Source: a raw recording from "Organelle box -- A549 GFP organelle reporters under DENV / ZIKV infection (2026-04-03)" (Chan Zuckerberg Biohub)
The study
Live A549 human lung adenocarcinoma cells, each well carrying one GFP-tagged organelle marker, were imaged in 3D every 6 h on a spinning-disk confocal in two uninfected wells, one Dengue-virus-infected well and one Zika-virus-infected well. The collection allows each marker to be compared across conditions.

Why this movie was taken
It is one of 17 uninfected control fields for this marker, from well A4; nobody chose it for what it shows. Left panel: GFP-tagged RPL36, a marker for ribosomes, as the archive's maximum projection (gamma 0.7), which may not span the cells' whole depth; the brightest parts can saturate. Right panel: label-free phase of the same field, one plane. No virus was added to this well. There are only 4 frames, at 0, 6, 12 and 18 h after the first frame; in infected wells filming began a few hours after virus was added, dose not given. Scale 0.352 µm per pixel. Cells can move, divide or detach unseen between frames. Bleaching, drift and focus are uncorrected. Fields of one well may overlap and are not independent replicates. The machine-predicted nucleus and membrane channels are not shown.

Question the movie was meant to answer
Without virus, where is the RPL36 signal in the cells, and do its distribution and brightness, or the cells' number and shape, change over 18 h?

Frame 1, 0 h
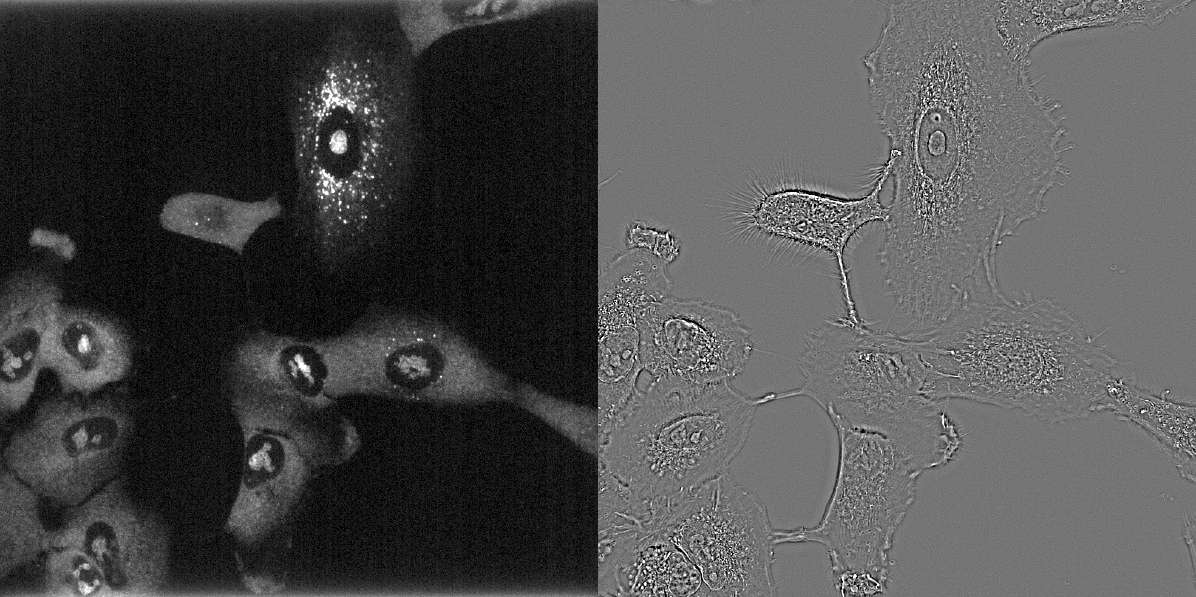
These A549 cells are being followed through their ribosome production line. RPL36 is a protein of the large (60S) ribosomal subunit. From other work, such proteins are made in the cytoplasm, imported into the nucleus, assembled with rRNA in the nucleolus, and exported in pre-60S particles that mature into translating ribosomes. Flaviviruses depend on host ribosomes, so this uninfected well shows how much the marker and the cells change over 18 h without virus.

Most of the roughly dozen cells, some cut off by the field edge, now show the pattern expected of active ribosome assembly: RPL36-GFP fills the cytoplasm diffusely, is sparse in the nucleoplasm, and concentrates in one or several irregular nucleoli. The signal cannot separate mature ribosomes from free tagged protein.

Two cells depart from this. A very large, flat cell has a single rounded nucleolus and many bright perinuclear puncta over weak diffuse signal; these may be lysosomes holding degraded ribosomes or autofluorescent material, or aggregated tagged protein. Its small neighbour bristles with fine fibres, probably retraction fibres left as its edge withdrew, and has only a faint nuclear shadow without a clear nucleolus. It could be entering or leaving division, or stressed. Heterogeneity therefore exists without infection, and the cells have open space to spread into.

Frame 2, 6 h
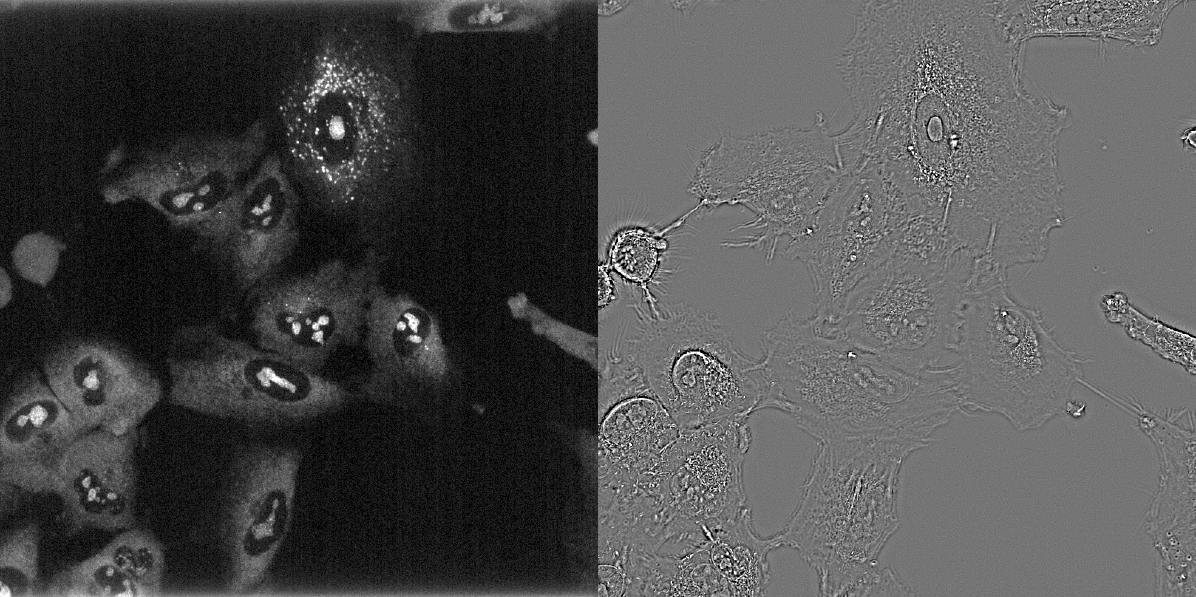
RPL36-rich nucleoli persist, so ribosome assembly has probably continued while cells divide or crawl into open space; they now cover about 61% of the field, from 52%. The small fibre-fringed cell beside the giant cell is gone, and two spread cells of similar size lie near its place, each with several RPL36-rich nucleoli. They are probably its daughters, which would favour the earlier idea that it was near division, although migration could explain them across an unseen 6 h. In other cells, small nucleoli form at active rDNA sites after mitosis, then fuse (PMC3963894).

At the field edge nearest those two, a rounded cell with retraction fibres, about 16 µm across, touches a second one cut by the edge. Both show even RPL36 without nucleoli. That fits mitosis or its immediate aftermath, but cells rounding as they detach also leave retraction fibres (PMC10165398). One small lobed nucleus elsewhere holds many fine RPL36 specks instead of compact nucleoli, as a nucleus re-forming after division or a stressed one might.

The central group now shows four cells instead of three, by division or arrival. Several spread cells have dimmer cytoplasm but bright nucleoli, probably partly because they are thinner. Across the open space, a narrow cell with a knobbed tip ends free, its nucleus outside the field. The giant cell keeps its single nucleolus and its puncta, so these are a lasting state.

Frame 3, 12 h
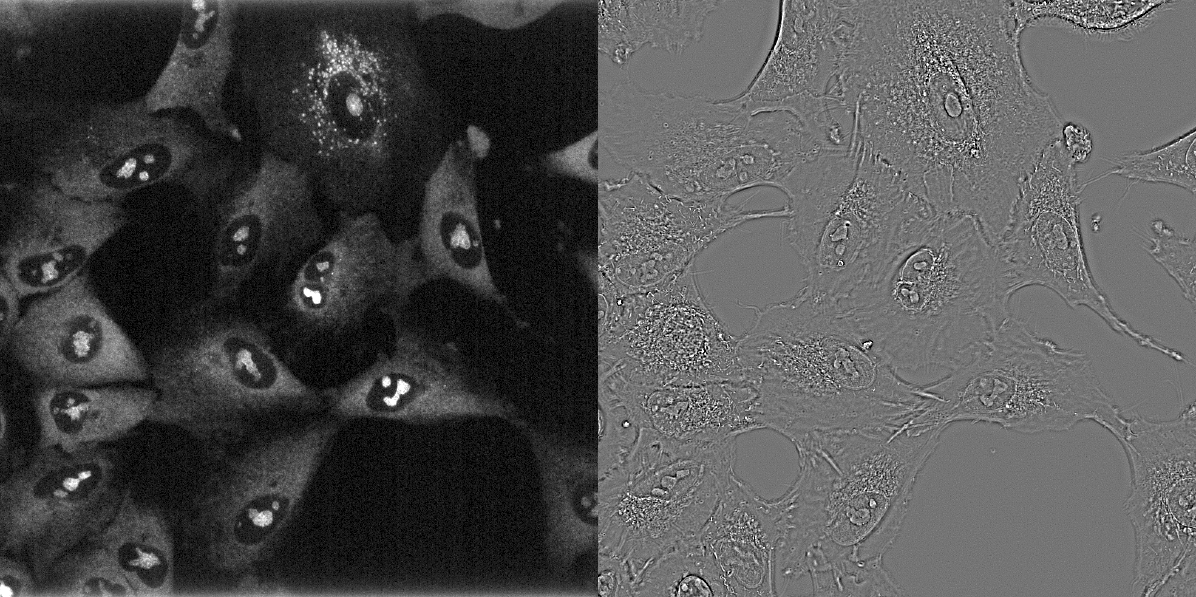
Every cell whose nucleus is in view still has RPL36-rich nucleoli, so ribosome assembly probably continues as the population fills more of its open space, covering about 76% of the field. The two rounded cells at the field edge are gone. Only one spread cell with RPL36-rich nucleoli lies fully in view near their place: this is compatible with mitosis and re-spreading, but detachment and immigration remain possible. On the opposite side, a whole cell now trails a long thin tail, its rear still stretched behind it. The tail points back toward where the narrow cell ended at 6 h, so that cell has probably crawled further in.

Nucleoli look durable: several recognisable cells moved yet kept nearly the same pattern, including one elongated nucleolus and one set of three. In the central group, the nucleoli of two cells, already bright at 6 h, now saturate the signal. One cell appears to have fewer than the several it probably had at 6 h, consistent with fusion, and its nucleus looks pinched. Their brightness could mean more RPL36 entering assembly, slower export, or a taller, less spread cell.

The giant cell keeps its single nucleolus, but its puncta now gather mainly toward one end of the nucleus, as lysosomes often do, though their identity remains untested. Its nucleolus and its punctate signal have both dimmed by about a third since 6 h, while the three-nucleolus cell has brightened, so field-wide bleaching alone is a poor explanation.

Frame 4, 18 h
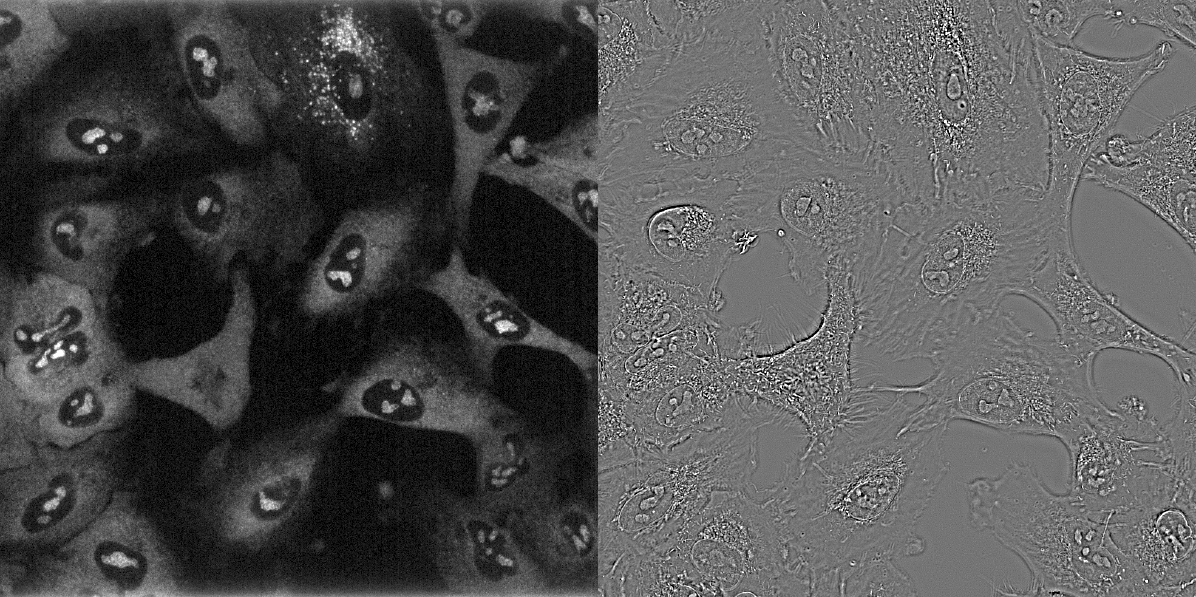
The RPL36-rich nucleoli persist in nearly every nucleus in view, while one cell has probably begun dividing. A contracted triangular cell, perhaps the one that held an elongated nucleolus here at 12 h, now carries RPL36 almost evenly, with only a ragged, faint shadow where its nucleus should be and no nucleoli. This fits early mitosis, with the nuclear envelope open and condensed chromosomes excluding ribosomes. It resembles the fibre-fringed cell at 0 h, making division a likelier reading there too.

Nearby, two irregular nuclei with stringy, multiple and very bright nucleoli lie side by side with no visible boundary between them. They lie near where one cell with a single ragged nucleolus and similarly bright cytoplasm stood at 12 h, so recent sisters are the likeliest reading; a binucleate cell or overlapping cells remain possible.

The striking nucleolar brightness in two central cells has faded, so it was temporary, and the apparently pinched nucleus now looks like a single oval. The giant cell's puncta stay one-sided, densest at the same end and along one flank of its nucleus, and its nucleolus has dimmed again, to about half its 6 h level.

More cells occupy the field, now about 90% covered. Three nuclei with several small nucleoli lie in a corner that was mostly empty at 12 h, by division or arrival, yet the nucleolar-cytoplasmic pattern persists without virus. Nucleolar loss or brightening alone would therefore not indicate infection.

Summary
These A549 cells build large ribosomal subunits in nucleoli and use mature ribosomes in the cytoplasm. From other work, RPL36 enters the nucleus, joins 60S precursors in the nucleolus and leaves within them. From 0 to 18 h, nearly every cell with its nucleus in view kept the matching pattern: RPL36-rich nucleoli, sparse nucleoplasm and diffuse cytoplasmic signal. This shows where the protein resides, not its production rate.

Most exceptions fit the cell cycle. The fibre-fringed cell at 0 h was replaced by two spread cells at 6 h, probably daughters. Two rounded cells at 6 h were gone by 12 h, and a contracted cell at 18 h lacked nucleoli, probably in early mitosis. Two central cells had nucleoli that were bright at 6 h, brightest at 12 h and faded by 18 h. The population spread and crowded, by division, migration or both. Throughout, the giant cell kept a dominant nucleolus and perinuclear puncta, but both dimmed and the puncta became one-sided.

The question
Partly answered. RPL36 is nucleolar and diffusely cytoplasmic in all four frames, with no shared change in distribution. Typical nucleolar brightness stayed within about 5% between frames, while single cells rose or fell: very bright nucleoli occur in different cells at every time. Bleaching, focus, cell thickness, saturation and the projection keep this from being a measure of protein amount. Visible cells rise from about a dozen at 0 h to about twenty or more at 12 and 18 h, including cells cut by the edge; division and immigration cannot be separated. Cells cover about 52, 61, 76 and 91% of the field at 0, 6, 12 and 18 h. Shapes vary from flat to elongated, rounded or contracted. One field cannot represent the well, and no infected comparison is made here.

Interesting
1. The giant cell keeps its puncta for 18 h, but they shift from surrounding the nucleus to lying mainly at one end and one flank. Their summed signal falls by almost half, and the nucleolus also dims by about half, while some neighbours brighten. The puncta could be lysosomes holding ribosomes, autofluorescence or tagged-protein aggregates. Persistence is certain; identity and the cause of dimming are unknown. Image untagged cells, co-stain LAMP1, and block autophagy. DNA content and senescence markers would test whether its size reflects polyploidy or senescence.

2. Two central cells have bright nucleoli that peak at 12 h and fade by 18 h, assuming they are the same cells. This could reflect faster RPL36 entry, slower pre-60S export or changing cell height. Confidence in a biological cause is low. Frequent full-depth imaging, nascent-rRNA labelling and photobleaching recovery could separate these.

3. At 18 h, two adjacent nuclei have stringy, multiple nucleoli and no visible boundary between them, near where a single nucleus lay at 12 h. They are probably recent sisters whose nucleoli are reforming, but a binucleate cell or overlapping cells remain possible. Confidence is moderate. Imaging every few minutes with DNA and membrane labels would distinguish these and show whether nucleoli later fuse.

